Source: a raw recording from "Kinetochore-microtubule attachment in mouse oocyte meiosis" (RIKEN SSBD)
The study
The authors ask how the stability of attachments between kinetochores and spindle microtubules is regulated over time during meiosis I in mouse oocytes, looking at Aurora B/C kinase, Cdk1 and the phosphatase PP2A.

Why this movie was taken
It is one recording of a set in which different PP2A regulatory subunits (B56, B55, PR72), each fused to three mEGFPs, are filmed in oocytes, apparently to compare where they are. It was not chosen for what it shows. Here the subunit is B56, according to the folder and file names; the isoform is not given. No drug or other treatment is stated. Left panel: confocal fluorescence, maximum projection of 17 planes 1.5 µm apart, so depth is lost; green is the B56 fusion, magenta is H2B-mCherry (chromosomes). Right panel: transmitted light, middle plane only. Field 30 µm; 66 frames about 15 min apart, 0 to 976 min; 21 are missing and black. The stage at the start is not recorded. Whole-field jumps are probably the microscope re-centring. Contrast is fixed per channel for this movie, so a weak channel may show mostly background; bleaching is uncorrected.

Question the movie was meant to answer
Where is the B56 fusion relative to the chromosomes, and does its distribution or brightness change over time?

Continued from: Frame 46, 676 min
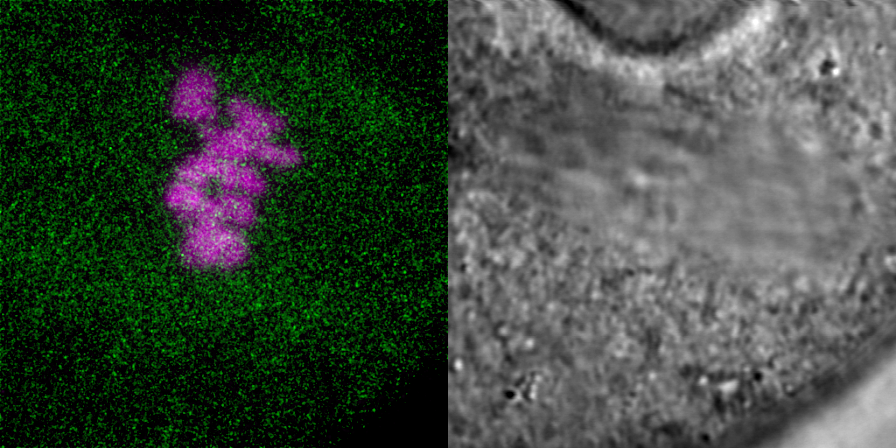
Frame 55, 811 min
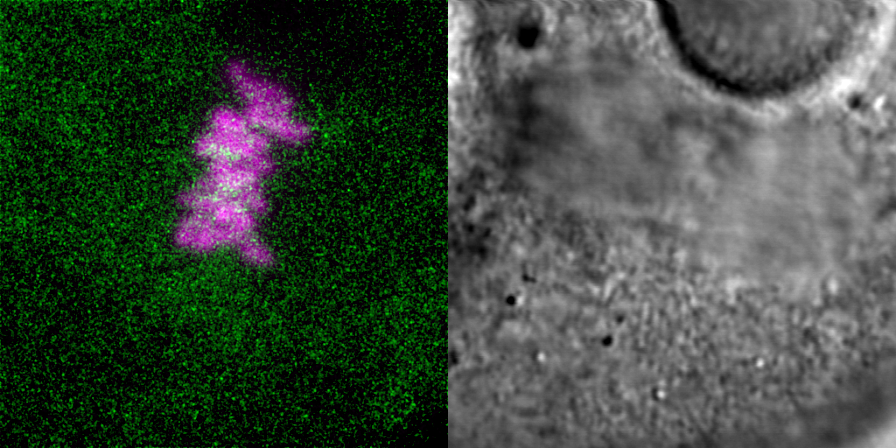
The oocyte first loosened its chromosome plate, then drew it together again, with no visible anaphase. At 691 min about a dozen H2B bodies stood partly apart, one well off beside the rounded neighbour. By 751 min this body or its replacement was back, and no fully detached body is seen since. By 811 min the plate is about 13 by 7 µm, near the middle of a smooth spindle zone over 20 µm long, though an oblique cluster and a tapered arm still stick out at its ends. Balanced pulling has probably improved congression, as expected on the way to metaphase II arrest.

The rounded neighbour now presses toward the spindle and coincides with a B56-poor area. Smooth, sharply bounded and lacking both B56 and H2B, it remains best read as an inclusion in the cytoplasm.

The B56 fusion dipped at 691 min, recovered by 751 min, then partly faded. Its excess over chromosomes meanwhile keeps growing, about threefold between 676 and 811 min, even where H2B is equally bright. Chromosomes are therefore probably gathering B56, mostly mid-plate. It is not resolved into kinetochore pairs.

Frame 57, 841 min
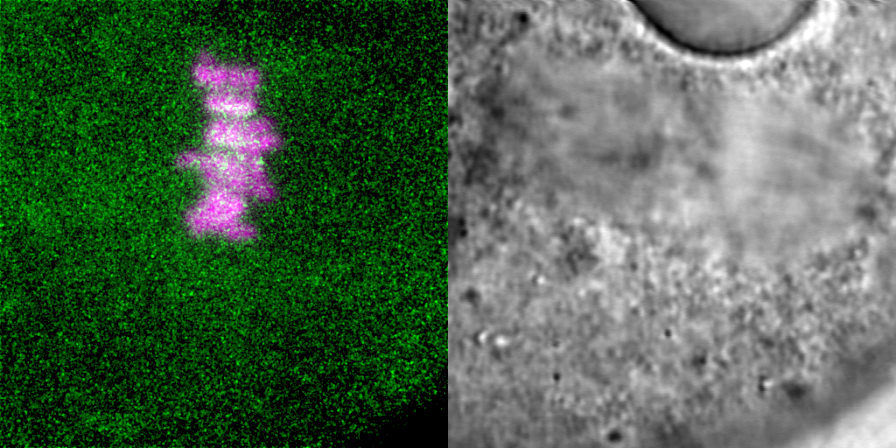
The oocyte has improved chromosome congression again, without visible anaphase. By 826 min the oblique cluster at one end of the plate had swung into line, and by 841 min the tapered arm at the other end no longer stuck out. H2B now forms a narrow plate, about 13 by 6 µm, of short blocks stacked side by side across the spindle axis, with one thin arm pointing poleward. Balanced pulling on sister kinetochores probably drew them in. The plate sits mid-spindle, in a smooth, streaked zone about 25 µm long. Such alignment suits metaphase II.

Granular cytoplasm now lies between the spindle and the smooth rounded inclusion, so the spindle is no longer pressed by it.

The B56 fusion brightens throughout the cytoplasm, and its signal on the chromosomes stands further above it. It crosses the central blocks as bands that are narrower than the H2B along the spindle axis, not as paired foci at their poleward ends. That pattern fits a weak pool between or around sister centromeres, where Sgo2 can bring PP2A-B56 in other work [PMC7072534], but centromeres are unmarked.

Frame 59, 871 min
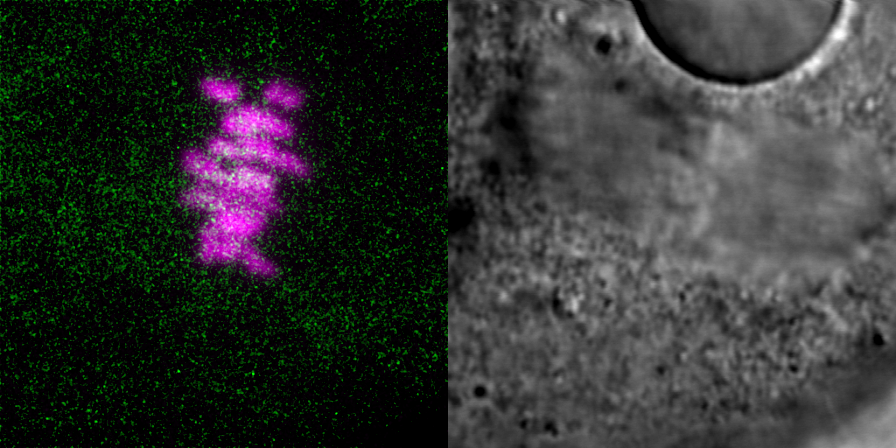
The oocyte keeps its spindle bipolar, but its chromosomes do not stay tightly aligned. By 856 min one chromosome or arm reached about 4 µm toward a pole from mid-plate; by 871 min it is back or replaced, and the plate has loosened to about 13 by 8 µm. Its H2B bodies are now clearer, parallel rods, slanted slightly like the spindle streaks, as expected under opposing pull. Two bodies at one end lie on opposite sides of the equator, about 4 µm apart. They could be a separated pair of sisters or two unrelated misaligned chromosomes. The rest stay together, so this is not anaphase II.

The B56 fusion falls sharply throughout the cytoplasm while H2B stays bright. The chromosomes now carry more than twice the signal of the cytoplasm beside them, in bands that run along individual rods, so overlying cytoplasm cannot explain it. Equally dim cytoplasm around bright chromosomes at 360 min showed no excess, which argues against bleed-through. Some of the signal breaks into small spots, but no consistent kinetochore pairs appear.

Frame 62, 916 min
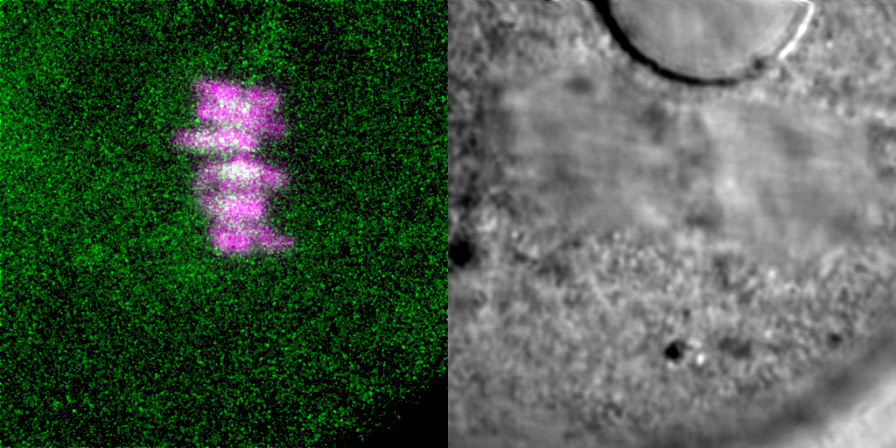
The oocyte has drawn its chromosomes back into line on a bipolar spindle, again without visible anaphase. By 901 min the two end bodies that straddled the equator had become a row of smaller bodies with a narrower gap, and by 916 min they form one block with their neighbours. They were therefore probably misaligned chromosomes or a stretched pair, not a lasting separation. The plate is now about 12 µm long with a core about 5 µm wide, though one rod points toward one pole, an arm near the far end points toward the other, and a gap has opened mid-plate. Spindle pull probably keeps repositioning individual chromosomes around a metaphase II plate.

The B56 fusion brightens through the cytoplasm, most beyond one spindle pole. Signal over chromosomes rises too, strongest in a mid-plate patch, while equally H2B-bright blocks lower in the plate show less. Uniform bleed-through poorly explains that difference, and the excess over the surroundings is the largest so far, so chromosomal, possibly centromeric, B56 is the better reading. A few spots appear, but no consistent kinetochore pairs.

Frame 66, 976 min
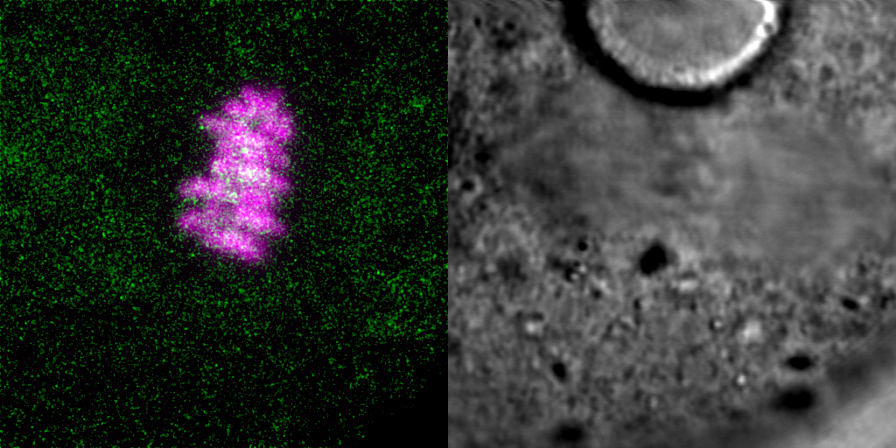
The oocyte ends the recording with its chromosomes held mid-spindle and no second anaphase in view. By 946 min the mid-plate gap had closed and H2B bodies were staggered across the equator. By 976 min they form a lobed plate about 12 by 7 µm, its lean reversed, with two arms pointing toward one pole. Opposing spindle forces probably keep shifting individual chromosomes; rotation may explain the lean. CSF arrest at metaphase II, the normal stop of an unfertilised egg, fits best.

The B56 fusion falls through the cytoplasm, sharply by 976 min, while H2B stays bright. Similar dips have reversed before, so lasting loss is unproven. The signal on the chromosomes falls less and is now more than three times that beside them, the strongest contrast of the movie. It lies mainly along the plate's middle and less at its H2B-bright upper end. B56 has therefore probably built up on chromosomes during meiosis II while remaining mainly cytoplasmic before that. Many small spots now lie on H2B, but they form no consistent kinetochore pairs.

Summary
This oocyte resumed meiosis, built a bipolar spindle, most likely completed anaphase I and then held a metaphase II spindle until the end. At 0 min the germinal vesicle was intact, with uncondensed chromatin around a nucleolus; the envelope barrier was lost by 15 min and the nucleolus by 30 min. Rising Cdk1 activity normally drives these steps. Chromosomes separated by 60–75 min and stayed scattered at 135–165 min. From 195–210 min elongated, parallel bivalents suggested opposing spindle pull on homologous kinetochores.

Between 360 and 390 min the H2B area and total signal in view fell by about half, and a compact set about 9 µm across, with about 60% of the earlier signal, was left at 420–435 min. This fits anaphase I, although blank frames hide the separation and the partner set was out of view. At 480 min chromosomes were scattered on both sides of a cleft between two cytoplasms, the second probably the polar body; sister oocytes do the same after dividing. From 541 min a bipolar spindle held one set, with half the meiosis I signal at first, in a plate that kept loosening and tightening until 976 min. Metaphase II arrest fits best, though chromosomes were never counted. The smooth sphere beside the spindle, without H2B or B56, is probably a cytoplasmic inclusion, not a polar body.

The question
The movie answers this largely. Through meiosis I B56 is cytoplasmic: mostly excluded from the nucleus at 0 min, it enters the chromosome region by 15–30 min and shows no overall enrichment on chromosomes up to 360 min. A few spots on H2B at 240–360 min exceed chance and may be kinetochores, but they are sparse and unpaired. The compact set at 420–435 min carries less B56 than its surroundings. From 541 min this reverses: the excess on chromosomes rises steadily, until at 976 min they are more than three times brighter than the cytoplasm beside them. Equally bright H2B in dim cytoplasm at 360 min showed none, so bleed-through is an unlikely cause. Cytoplasmic brightness is lower late, with repeated dips and recoveries; same-day sister oocytes also swing, partly in step with each other, so these are probably an imaging effect. Centromeres are unmarked, so kinetochore and chromosomal pools cannot be told apart.

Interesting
1. B56 builds up on chromosomes in meiosis II, as bands narrower than the H2B along the spindle axis. In other work Sgo2, which recruits PP2A, is displaced at meiosis I exit and returns at high levels toward metaphase II [PMC12436617]. The build-up is fairly certain here and weaker in two sister oocytes; the Sgo2 link is a guess. A centromere marker and Sgo2 depletion would test it.

2. The oocyte's chromosomes scattered at 480 min, then regathered by 511–541 min. This is probably one spindle being replaced by the next, since sister oocytes do it too. Faster imaging with spindle and membrane markers would show how, and chromosome spreads would reveal any segregation error.

3. The nuclear envelope kept most B56 away from prophase chromatin, so breakdown may time PP2A-B56 access to chromosomes. The exclusion is clear, but the bulky triple mEGFP may cause it. Immunostaining of endogenous B56 isoforms, a smaller tag and nuclear-export inhibition would separate these.

